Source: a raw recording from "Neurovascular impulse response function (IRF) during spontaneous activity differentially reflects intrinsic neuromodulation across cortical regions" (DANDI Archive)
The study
The authors use widefield imaging of dorsal cortex in awake, head-fixed mice to ask whether the coupling between spontaneous neuronal activity and blood changes depends on neuromodulators. Pupil, whisking and body movement track arousal.

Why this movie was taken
It is one of many resting-state recordings, not chosen for its content; it may be uneventful. Female Thy1-jRGECO1a mouse with EEG electrodes and windows over both hemispheres, anterior up (the picture may be rotated or mirrored). Left: population neuronal calcium (jRGECO1a). Middle: norepinephrine (GRAB-NE). Right: total haemoglobin (blood volume). All show the same field as change from each pixel's clip median: brighter is more, darker is less; black is outside exposed cortex. Ranges: calcium -5.2 to +11.3% dF/F, GRAB -5.1 to +5.0% dF/F, haemoglobin -2.2 to +3.1 uM. No stimulus. 0-54 s, 181 frames, 0.3 s apart; middle and right panels are sampled every 0.6 s, with alternate frames interpolated. Pupil (median 47% of eye diameter) was 41-43% at 10-18 s, 51-59% at 18-44 s, then fell to 41%; body movement was highest at about 18-30 s. Single cells are not resolved; vessel artefacts can remain; motion and bleaching are uncorrected. Spatial scale not recorded.

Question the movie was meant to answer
How do calcium, norepinephrine and blood volume vary over time and across cortex at rest, and how do they relate to each other and to arousal?

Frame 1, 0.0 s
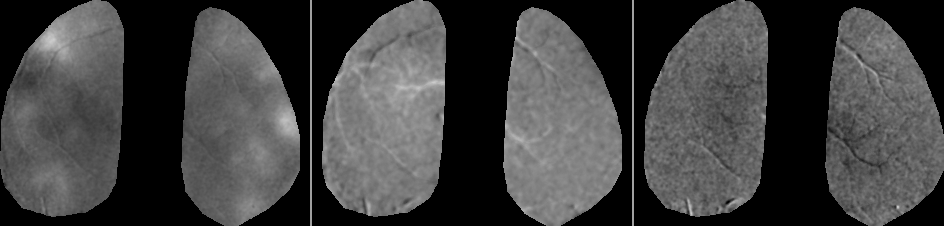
The dorsal cortex of an awake mouse is working without any imposed task, and three linked parts of it are being recorded. Excitatory neurons carrying jRGECO1a report summed calcium, from dendrites and axons as well as cell bodies. GRAB-NE reports norepinephrine, which locus coeruleus axons release widely across cortex, typically as arousal rises. Total haemoglobin reports blood volume. In other work, active neurons and astrocytes dilate nearby arterioles, so blood volume follows activity by about a second or more, while norepinephrine can constrict vessels and may reshape that coupling. The recording asks how the three move together as arousal drifts.

At the start the cortex is in a patchy, locally active state. Neurons are most active in a focus at the anterolateral edge of one hemisphere and another at the lateral edge of the other, with weaker patches behind, probably including sensory areas; the two strong foci are not mirror images, so this is not one synchronous bilateral event. Norepinephrine sits near or slightly above its clip median, fairly evenly, and blood volume is near or a little below its median, with no swelling matching the calcium foci yet. The sharp lines along large vessels may be motion or absorption artefacts rather than transmitter release or dilation.

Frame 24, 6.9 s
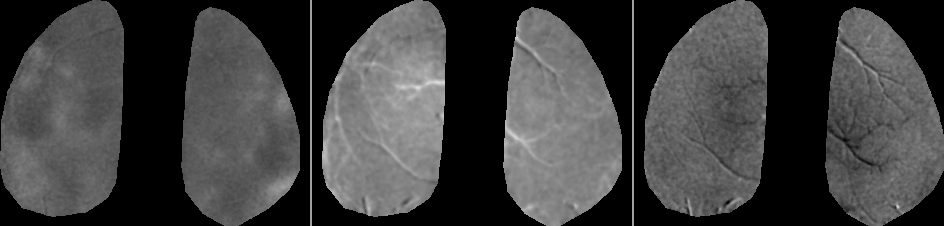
Cortical neurons keep reorganising their activity within about a second, as expected of quiet wakefulness. The opening foci merge at 0.3 s into a brief lift across lateral cortex of both hemispheres, then fade by about 1 s. Near 4.5 s, excitatory populations at roughly matching lateral sites in both hemispheres become active together, probably linked through the callosum or a shared thalamic input. That burst is gone by 5.7 s, when lateral cortex is below its median, most on one side, and only weak patches remain now. So bilateral coordination does occur, unlike in the opening pattern.

GRAB-NE and blood volume do not drift smoothly; they swing in opposite directions. GRAB-NE rises by about 2% at 0.6 s as haemoglobin falls, both are back near their medians by 3.0 s, and a second, weaker swing peaks at 4.2-5.4 s before both return now. No swelling follows the 4.5 s foci by 6.9 s, so these brief events appear too weak to recruit visible dilation. Norepinephrine-driven constriction could explain the blood dips, but the two signals turn within the same 0.6 s sample and oppose each other along the same vessels, so residual blood absorption is at least as likely.

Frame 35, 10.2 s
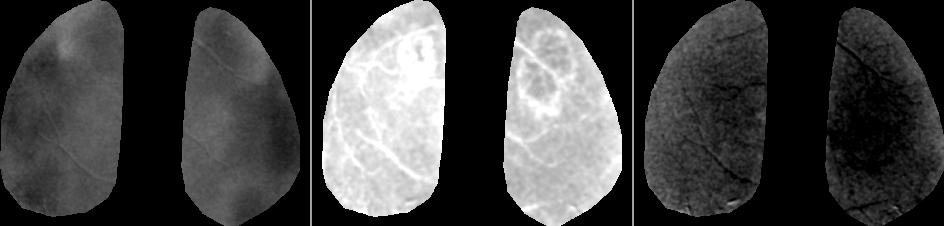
Norepinephrine appears to surge across both hemispheres at the end of this interval, while blood volume falls. GRAB-NE swings within about 1.5% of its median up to 9.6 s, opposite to blood as before, and then jumps by about 3% within one 0.6 s sample; haemoglobin, near its median at 9.0 s and falling by 9.6 s, darkens further, most deeply in the mid-hemisphere on one side. A locus coeruleus burst, with noradrenergic constriction of arterioles, would fit. The sharp vessel relief in all three signals at 9.0 s suggests a brief brain shift, so a small movement may have preceded it.

I would hold that reading loosely. The pupil stays small from 10 s, norepinephrine-driven constriction would normally lag release, and the paired anterior rings with dimmer centres look more like detector saturation or lighting than tissue release.

Excitatory activity does not surge with it. Roughly paired lateral foci appear at 7.5 s, posterior patches at 8.4 s and an anterolateral focus at 9.6 s; by 10.2 s calcium is mostly low, especially laterally in one hemisphere. None of these foci shows matching dilation so far.

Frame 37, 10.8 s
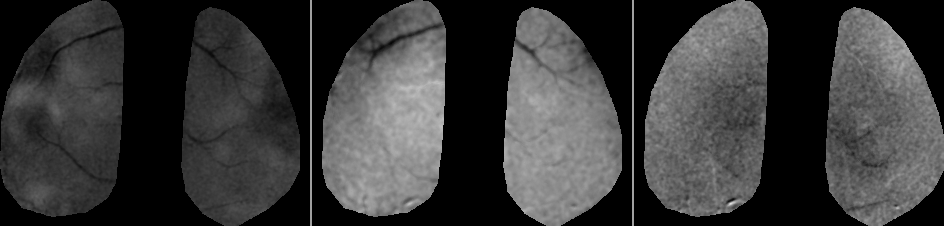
The apparent norepinephrine surge collapses within one 0.6 s sample, and blood volume rebounds to near its median at the same time, so the 10.2 s event was probably not a true locus coeruleus burst with constriction. Cleared transmitter and unbinding GRAB sensors usually take longer to lose such a signal, and arterioles rarely refill so fast. The anterior rings vanish too, and a large anterior vessel switches from bright to dark in the GRAB panel. A brief brain shift or lighting change would fit all of this. Norepinephrine now looks near or slightly above its median, lower in anterolateral cortex, but that gradient could carry the same contamination.

Excitatory neurons keep making local activity: small patches in the mid-lateral cortex of one hemisphere at 10.5 s give way to a stronger focus nearer its lateral edge by 10.8 s, with a weaker posterior patch. The opposite hemisphere has no comparable focus, and most cortex is below its median. The lateral blood rise begins too early to be a response to this focus.

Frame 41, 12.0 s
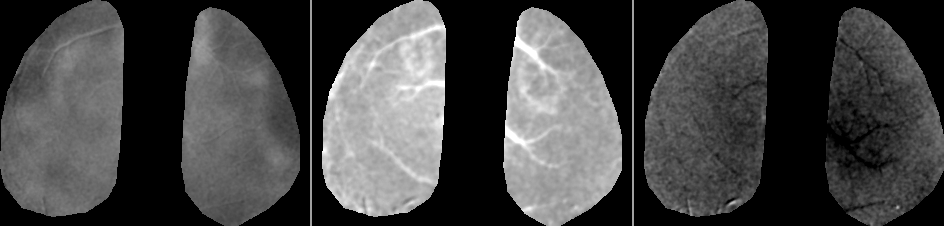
Excitatory populations pass through a fast bilateral sequence of activity. The lateral focus already present on one side strengthens and spreads by 11.1 s, then reaches anterolateral cortex at 11.4 s as a strong lateral focus appears in the other hemisphere. By 11.7 s anterior cortex falls below its median on both sides while mid and posterior cortex stay active; by 12.0 s calcium is more even, with an anteromedial focus on one side. Such slow, shared swings in excitability are common in quiet wakefulness and fit the small pupil.

GRAB-NE dips at 11.4 s and rises again at 12.0 s as blood volume falls, most deeply in medial cortex of one hemisphere. The rise is strongest along vessels where haemoglobin darkens, and the anterior rings return, so I still suspect leftover blood absorption more than norepinephrine release. This recurrence makes the one-off shift I proposed less likely; repeated movement, vascular or lighting fluctuation fits better. Vessel contrast in calcium also reverses, so part of its general lift may be optical. No focus shows matching dilation, though it is early.

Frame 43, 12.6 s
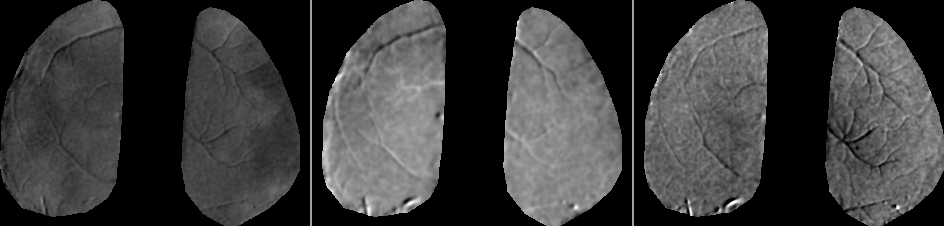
Excitatory populations drop into a shared quiet phase, ending the bilateral sequence. Calcium is already falling anteriorly at 12.3 s while roughly paired patches at the posterolateral edges stay active, probably sensory or association cortex; by 12.6 s these have faded and most cortex in both hemispheres lies below its median. Synchronised loss of excitatory drive is the likeliest cause, as in the up-and-down excitability swings of low arousal, though returning blood absorption could deepen the apparent fall.

Blood volume recovers to near or slightly below its median within 0.6 s, most in the medial cortex that had darkened rather than at the recent lateral foci, so this is not clearly neurovascular dilation. GRAB-NE falls back to its median and the anterior rings vanish, again too quickly for ordinary norepinephrine clearance. Paired bright and dark vessel edges in all three signals indicate a brain shift, so movement probably contributes to these repeated swings.

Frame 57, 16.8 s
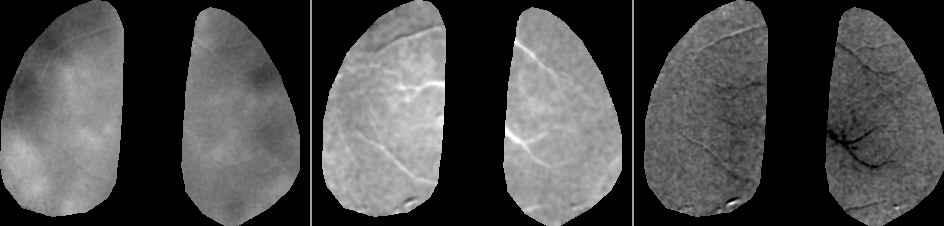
Excitatory cortex moves from repeated lateral activation to a broader medial and posterior active state. Streaky activity at 13.2 s is followed by a strong anterolateral focus at 14.1 s and a weaker lateral partner in the other hemisphere. Both weaken at 14.7 s and return at 15.3 s, so related circuits seem to be re-engaged, perhaps through callosal or thalamic input. By 16.2 s the anterolateral site has fallen below its median, and by 16.8 s much of the remaining cortex is active, most strongly posterolaterally on one side. Because blood volume was even lower at 14.1 s without this lift, reduced absorption alone is unlikely to explain it.

GRAB-NE and haemoglobin keep swinging oppositely, with GRAB-NE high near 14.1-14.4 s, low at 15.0-15.6 s and high again at 16.8 s. Recurrence about every 2 s suggests a physiological or sampling rhythm, perhaps aliased breathing or pulse, rather than the movement I favoured. A smaller norepinephrine rise may be hidden beneath. No matching blood swelling appears at the lateral foci over two seconds after 14.1 s.

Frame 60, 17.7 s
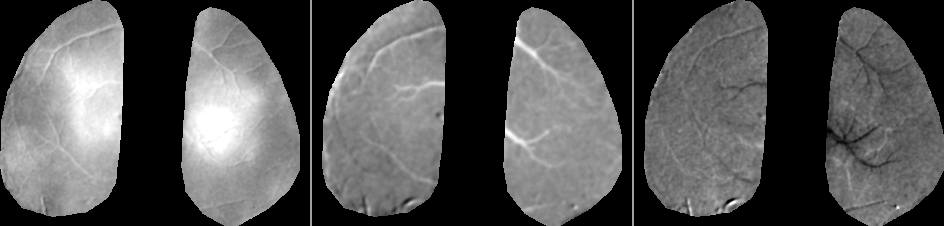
Excitatory neurons in medial cortex of both hemispheres abruptly become active together, the strongest calcium event so far. From 16.8 to 17.4 s activity builds modestly at paired medial-posterior patches while lateral cortex stays low; by 17.7 s the medial populations reach the top of the display range, expanding anteriorly, with a compact peak in one hemisphere and a more elongated one in the other. The site suggests medial motor cortex and trunk or hindlimb sensory cortex, probably engaged by movement: pupil and body movement increase from about 18 s, and sharper vessel edges suggest a brain shift. Whether the activity helps start the movement or reflects feedback from it cannot be resolved here.

GRAB-NE drops by 17.4 s and is only slightly higher at 17.7 s, an interpolated sample, so norepinephrine shows no comparable surge yet. Blood volume recovers slightly before the burst and has no matching medial swelling, as expected this early. Unlike earlier weak foci, this one should be strong enough to test for a delayed vascular response.

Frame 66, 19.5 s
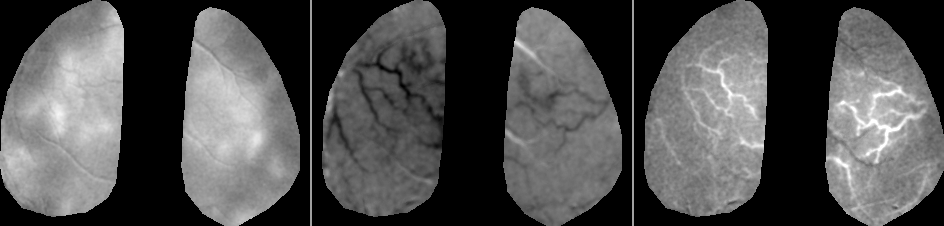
Surface arteries in both hemispheres begin to dilate, the first clear vascular response in this recording. From about 18.0 s, total haemoglobin rises along branching networks that look like pial arteries, faintly at first and strongly by 19.5 s. Tissue between them fills more slowly, while the neighbouring dark, medially converging trees, probably veins, lag. This progressive, single-polarity rise is hard to explain by brain shift. It shows within about 0.3 s of the medial burst's peak, but about 1.2 s after excitatory activity began climbing at 16.8 s. So the earlier build-up or movement-related arousal probably started it, and the burst then added drive, with dilation perhaps spreading upstream through the endothelium. Locomotion is known to drive robust arterial dilation in mouse cortex (PMC7556878).

Excitatory drive is sustained: the medial burst fades by 18.3 s, an anterolateral focus follows in one hemisphere at 18.6 s, and broad bilateral activity returns at 18.9-19.2 s before fragmenting into patches. The vessels are therefore probably integrating several bouts.

GRAB-NE darkens along the same arteries and across one hemisphere. Blood absorption best explains the vessel pattern, so this does not establish a norepinephrine fall and could hide release.

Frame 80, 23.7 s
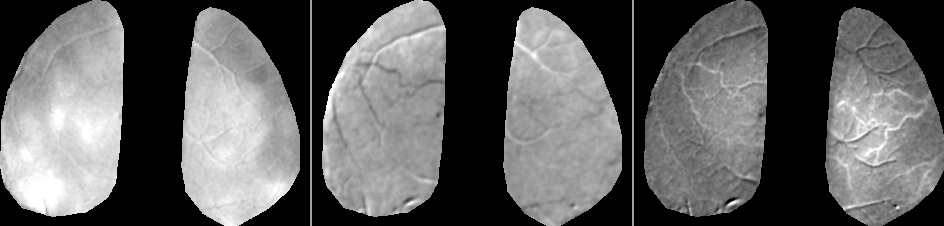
The pial arteries reach peak dilation at about 20.1 s and then narrow again, although excitatory activity stays high. Haemoglobin along their branches fades from 21.0 s, with a small refill in the fuller hemisphere near 21.6 s. By 23.7 s only the mid-to-posterior medial network of that hemisphere stays clearly filled, while anterior and lateral tissue is near its median. The initial swelling was therefore largely transient, and ongoing activity alone does not hold it.

Excitatory populations dip a little until 20.4 s, still far above their median, then re-engage abruptly in both hemispheres at 20.7 s. An anterior-to-mid band in one hemisphere stands out at 21.6 s, paired mid-cortical regions are strongly active by 23.1 s, and activity shifts to posterior cortex by 23.7 s, probably sustained by movement.

GRAB-NE is lowest at 19.8-20.4 s and recovers to over 1% above its median while blood volume is still above its own. Retreating absorption alone should only return it towards baseline, so a norepinephrine rise that helps constrict arterioles is plausible. Nor is the earlier fall simple absorption: GRAB-NE fell most in the hemisphere with the weaker blood rise. Repeated vein-edge relief indicates brain motion.

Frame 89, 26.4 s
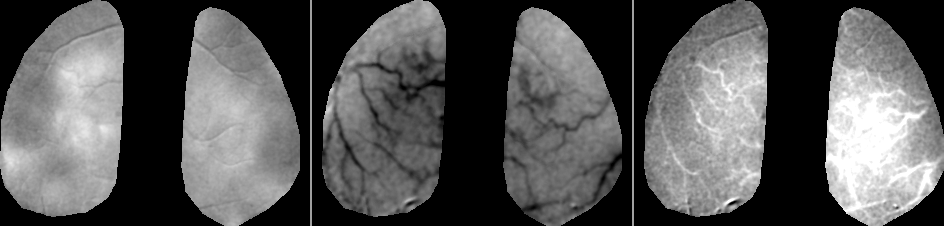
Blood volume surges again, this time filling tissue as well as surface arteries. Excitatory neurons first re-engage: an anteromedial population in one hemisphere fires strongly at 24.0 s, medial cortex of both hemispheres peaks about equally at 24.6 s, the strongest bilateral activity so far, and stays active through about 25.8 s before calcium falls. The arteries, still narrow at 24.6 s, refill from 25.2 s, and by 26.4 s much of the medial-to-posterior tissue in one hemisphere reaches the top of the display range.

This lag of 1-2 s fits neurovascular coupling, with dilated arteries probably feeding downstream microvessels. Yet one hemisphere gains about twice the blood for similar calcium, and blood volume there has swung further in both directions from the start, so vascular reactivity or optical sensitivity probably sets the difference. Its final jump takes one 0.6 s sample, so movement-related vascular drive or an optical contribution is plausible.

GRAB-NE falls from 25.2 s, first anteromedially in the less-filled hemisphere, then along vessels on both sides. Blood absorption probably dominates, but the mismatch with haemoglobin means it is not a simple mask. True norepinephrine remains uncertain, and absorption may also exaggerate the late calcium decline.

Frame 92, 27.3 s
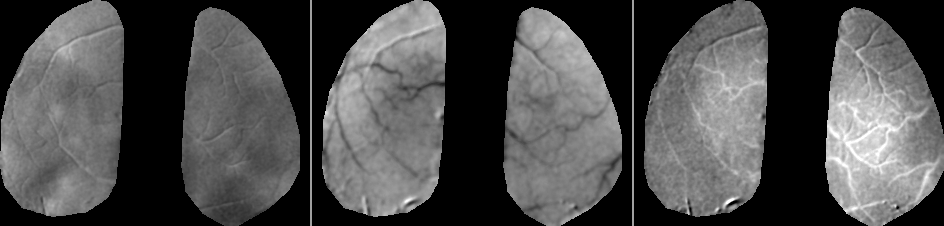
Excitatory populations wind down across both hemispheres. At 26.4 s calcium is still well above its median medially. It drops broadly by 26.7 s, apart from a brief posterolateral focus on one side that peaks near 27.0 s, and by 27.3 s it is only 2-3% above its median in one hemisphere and close to its median in the other. Blood absorption is retreating over the same interval, which should brighten jRGECO1a, so this decline is probably a real loss of activity.

Blood volume drains fastest from tissue, leaving a branching tree of surface vessels in the more strongly filled hemisphere. Its arteries are narrowing too, while the medially converging veins hold their blood longest, as expected when a volume surge passes from arteries through microvessels to the draining side. Anterior branches there also brighten, but paired bright and dark edges suggest that brain shift contributes.

GRAB-NE returns to near or slightly above its median, including the anteromedial patch, but vessels remain dark. Clearing blood explains much of this, so a norepinephrine rise driving the constriction remains possible but unproven.

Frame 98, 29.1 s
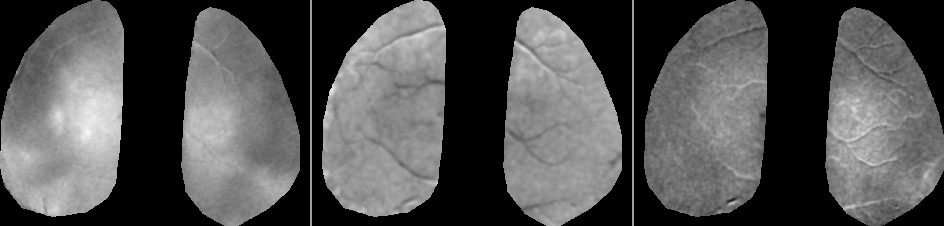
Excitatory populations re-engage in medial cortex of both hemispheres, ending the lull. Medial-to-posterior activity rises briefly at 27.9 s and sinks by 28.5 s, when patches at the lateral edges stay active. The balance then reverses: medial calcium climbs from 28.8 s and by 29.1 s is strong in one hemisphere and weaker in the other, while anterolateral cortex stays low. A compact site at the lateral border of the stronger zone is active at 27.9 s and again from 28.8 s, so the same local circuit is probably being re-recruited, perhaps a limb or trunk area driven by continuing movement. Haemoglobin changes too little after 28.5 s for clearing blood to explain this burst.

The pial arteries continue to narrow and their tree fades, though the medial tissue of the more filled hemisphere retains some blood. No new dilation is clear yet, as expected this early. GRAB-NE stays near or slightly above its median as its dark vessels fade, so no norepinephrine surge accompanies the burst.

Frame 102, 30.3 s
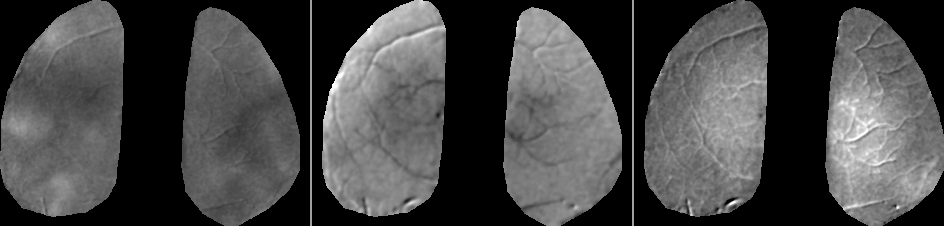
Medial cortex starts refilling with blood as its excitatory neurons fall quiet, a delayed response that fits neurovascular coupling. The medial burst breaks into compact foci by 29.4 s, with a strong lateral site recruited in one hemisphere, then contracts to a medial patch by 30.0 s. By 30.3 s most cortex is near or slightly above its median, leaving lateral and posterior patches; the period of strongest body movement is ending about now. Rising blood absorption may deepen the fall, but the uneven fading points to real loss of activity.

Haemoglobin rises in tissue and branching arteries between the 29.4 and 30.0 s samples, roughly a second after the burst. The larger rise is opposite the stronger calcium, so local drive alone does not set its size. That hemisphere's blood volume has swung about one and a half times as far in both directions throughout, so regional vascular reactivity or optical sensitivity is the likeliest reason.

GRAB-NE falls medially by a similar amount in both hemispheres, although blood rises about twice as far in one. Absorption probably contributes, though this mismatch leaves open imperfect correction or a true norepinephrine fall.

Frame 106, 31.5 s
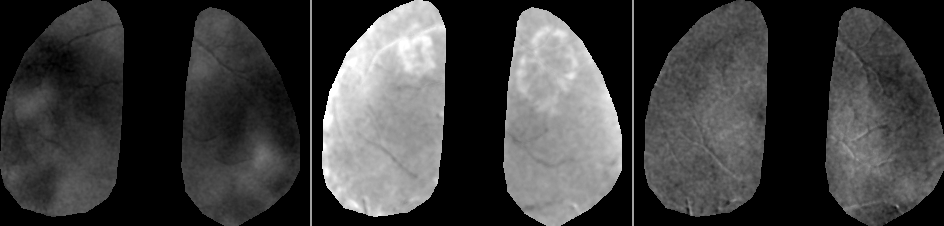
Medial cortex loses the blood it had just gained, while its excitatory neurons sink into a broader quiet phase. The refilling therefore peaks around 30.0-30.6 s and is draining by 31.2 s, with vessel branches in the more filled hemisphere still visible. This brief swelling fits withdrawal of vasodilator drive after the medial burst.

Calcium does not fall smoothly. An anterolateral site in one hemisphere is active at 30.6 s, patches persist through 31.2 s, and by 31.5 s most cortex is below its median except for a lateral focus on one side and a posterolateral one on the other. Clearing blood should brighten jRGECO1a, so this is probably a real loss of activity.

GRAB-NE climbs over successive samples, most along the anterolateral edge. The still-large pupil makes norepinephrine release, with constriction hastening the drainage, plausible. But the strongest GRAB-NE rise does not match the largest blood loss, and the anterior rings recur, so unmixed absorption and a lighting or detector effect remain alternatives.

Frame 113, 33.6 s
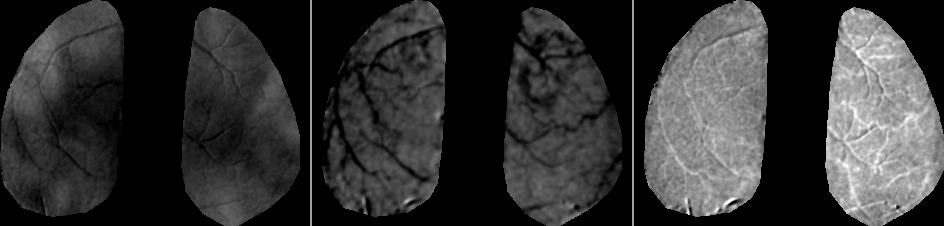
Blood volume rises diffusely across both hemispheres while most cortex is quiet. Haemoglobin stays low through 32.4 s, lifts by 33.0 s and by 33.6 s is raised almost evenly from anterior to posterior and from medial to lateral cortex, more in the hemisphere that has repeatedly filled more. Arteries, tissue and veins rise together, and the arteries stand out much less than at 19.5 s.

Excitatory activity was mainly lateral beforehand. Foci in both hemispheres appear at 31.8 s, weaken in one at 32.1 s, strengthen by 32.4 s and last until 33.0 s before fading. The lag of about a second would fit neurovascular coupling, but the filling reaches medial cortex where calcium was below its median. Shared drive from arousal, blood pressure or the systemic circulation is therefore the likelier cause.

GRAB-NE drifts down, then plunges by about 4% between the 33.0 and 33.6 s samples, deepest along vessels; the anterior rings invert from bright to dark. Absorption or an optical effect probably contributes, but GRAB-NE fell much less per unit of blood at 26.4 s. A true fall in norepinephrine now that strong movement has stopped is therefore possible too. Absorption may also deepen the late calcium fall.

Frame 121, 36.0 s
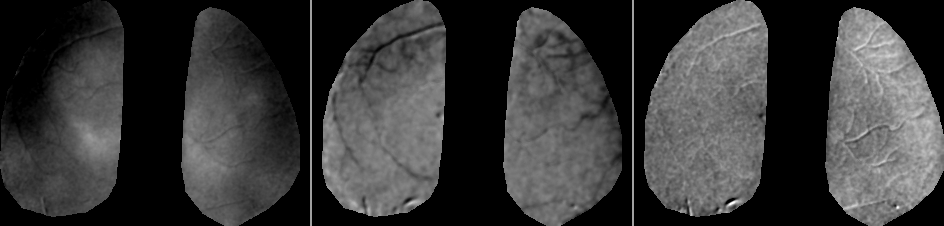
Excitatory activity alternates between lateral and medial cortex while blood volume falls. Anterolateral populations in both hemispheres are active at 33.9-34.5 s, then quiet as a lateral focus builds on one side, with a weaker partner opposite by 35.1 s. The anterolateral band returns by 35.7 s, but at 36.0 s it drops well below its median and medial-to-posterior cortex switches on in both hemispheres. Haemoglobin falls only slightly and evenly across that last step, so absorption cannot explain it; reciprocal sensorimotor networks, perhaps coordinated by thalamic or callosal input, probably can. Body movement is low from 30 to 36 s and picks up in the bin starting at 36 s, so the switch may belong to a new movement.

Blood volume drains steadily, to near its median in one hemisphere and more slowly in the fuller one, without matching swelling at the 35.1 s lateral focus. Late paired vessel edges there suggest brain shift.

GRAB-NE recovers only partly, to about 1% below its median, medial-posterior tissue leading in one hemisphere, while anterior vessels stay dark. It was higher at 21-25 s with similar or greater blood volume, so absorption does not account for the whole deficit; a fall in norepinephrine after movement or a slow optical drift could.

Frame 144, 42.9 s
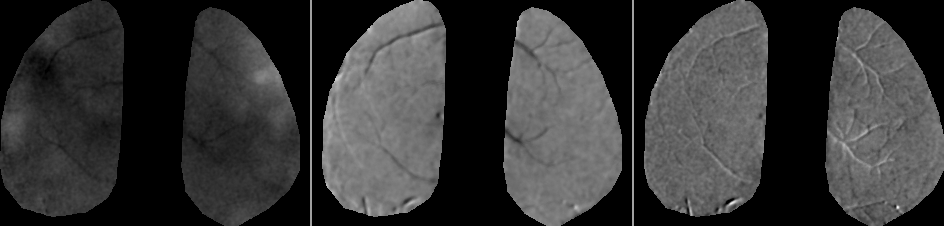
Medial cortex completes one more blood response, then both hemispheres settle into a lower-activity state. The medial calcium burst lasts until about 37.2 s as body movement resumes. Haemoglobin rises in tissue by 36.6 s and along arteries to a maximum at 37.2-37.8 s, one to two seconds after the burst began, fitting neurovascular coupling. Calcium and the added medial blood are both similar in the two hemispheres, though one already held more blood. By 38.4 s the filling is confined mainly to medial and mid-cortex; after weaker rises near 39.0 and 40.8 s blood volume sinks to near or below its median, with a few vessels in the fuller hemisphere still visible.

Excitatory activity shrinks to weak medial and lateral patches, leaving lateral foci in both hemispheres by 42.9 s. Draining blood should brighten jRGECO1a, so the loss is probably real. This resembles the early low-arousal pattern, yet the pupil remains large, so cortex appears to quieten before it constricts.

GRAB-NE plunges at 37.2 s, with dark anterior rings, returns to its median at 38.4 s and falls again at 39.0 s, too fast for ordinary norepinephrine dynamics. It then stays about 1% below its median to 41.4 s and ends just below it, so no norepinephrine rise is evident.

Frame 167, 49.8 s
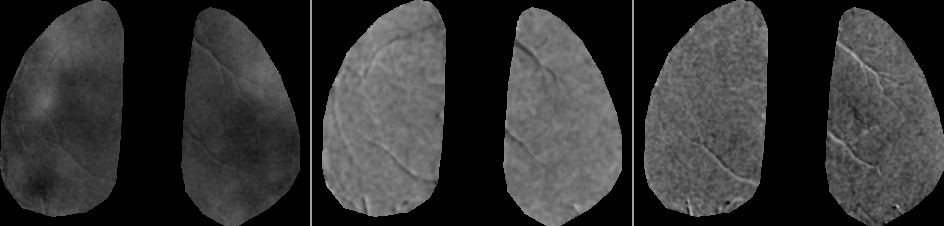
The cortex goes back to the low-arousal pattern seen around 10-16 s as the pupil constricts: excitatory activity is local and keeps moving, and no large medial bursts appear. Calcium rises at an anterior site in one hemisphere by 44.1 s. A strong posterolateral focus follows in the other at 45.3 s, then a mid-cortical focus back on the first side at 46.2 s. By 48.6 s, mid-to-lateral foci are active in both hemispheres, so some callosal or thalamic coordination probably persists; by 49.8 s only weak patches remain.

Blood volume again swings across both hemispheres, higher at 46.2 and 48.6 s and lower at 47.4 and 49.8 s. The 46.2 s rise comes about a second after the posterolateral focus but is not centred there, so a shared respiratory, vasomotor or aliased pulse rhythm explains it better than local coupling. Its return at small pupil size suggests a link with quiet states.

GRAB-NE plunges at 46.2 s as blood rises, but falls further at 46.8 s while blood is already draining, so absorption is not the whole cause. It recovers by 47.4 s and ends about 0.5% below its median, averaging nearly 1% below since 44 s with blood volume near its median. A modest norepinephrine fall accompanying constriction is therefore plausible, though uncorrected bleaching would look similar.

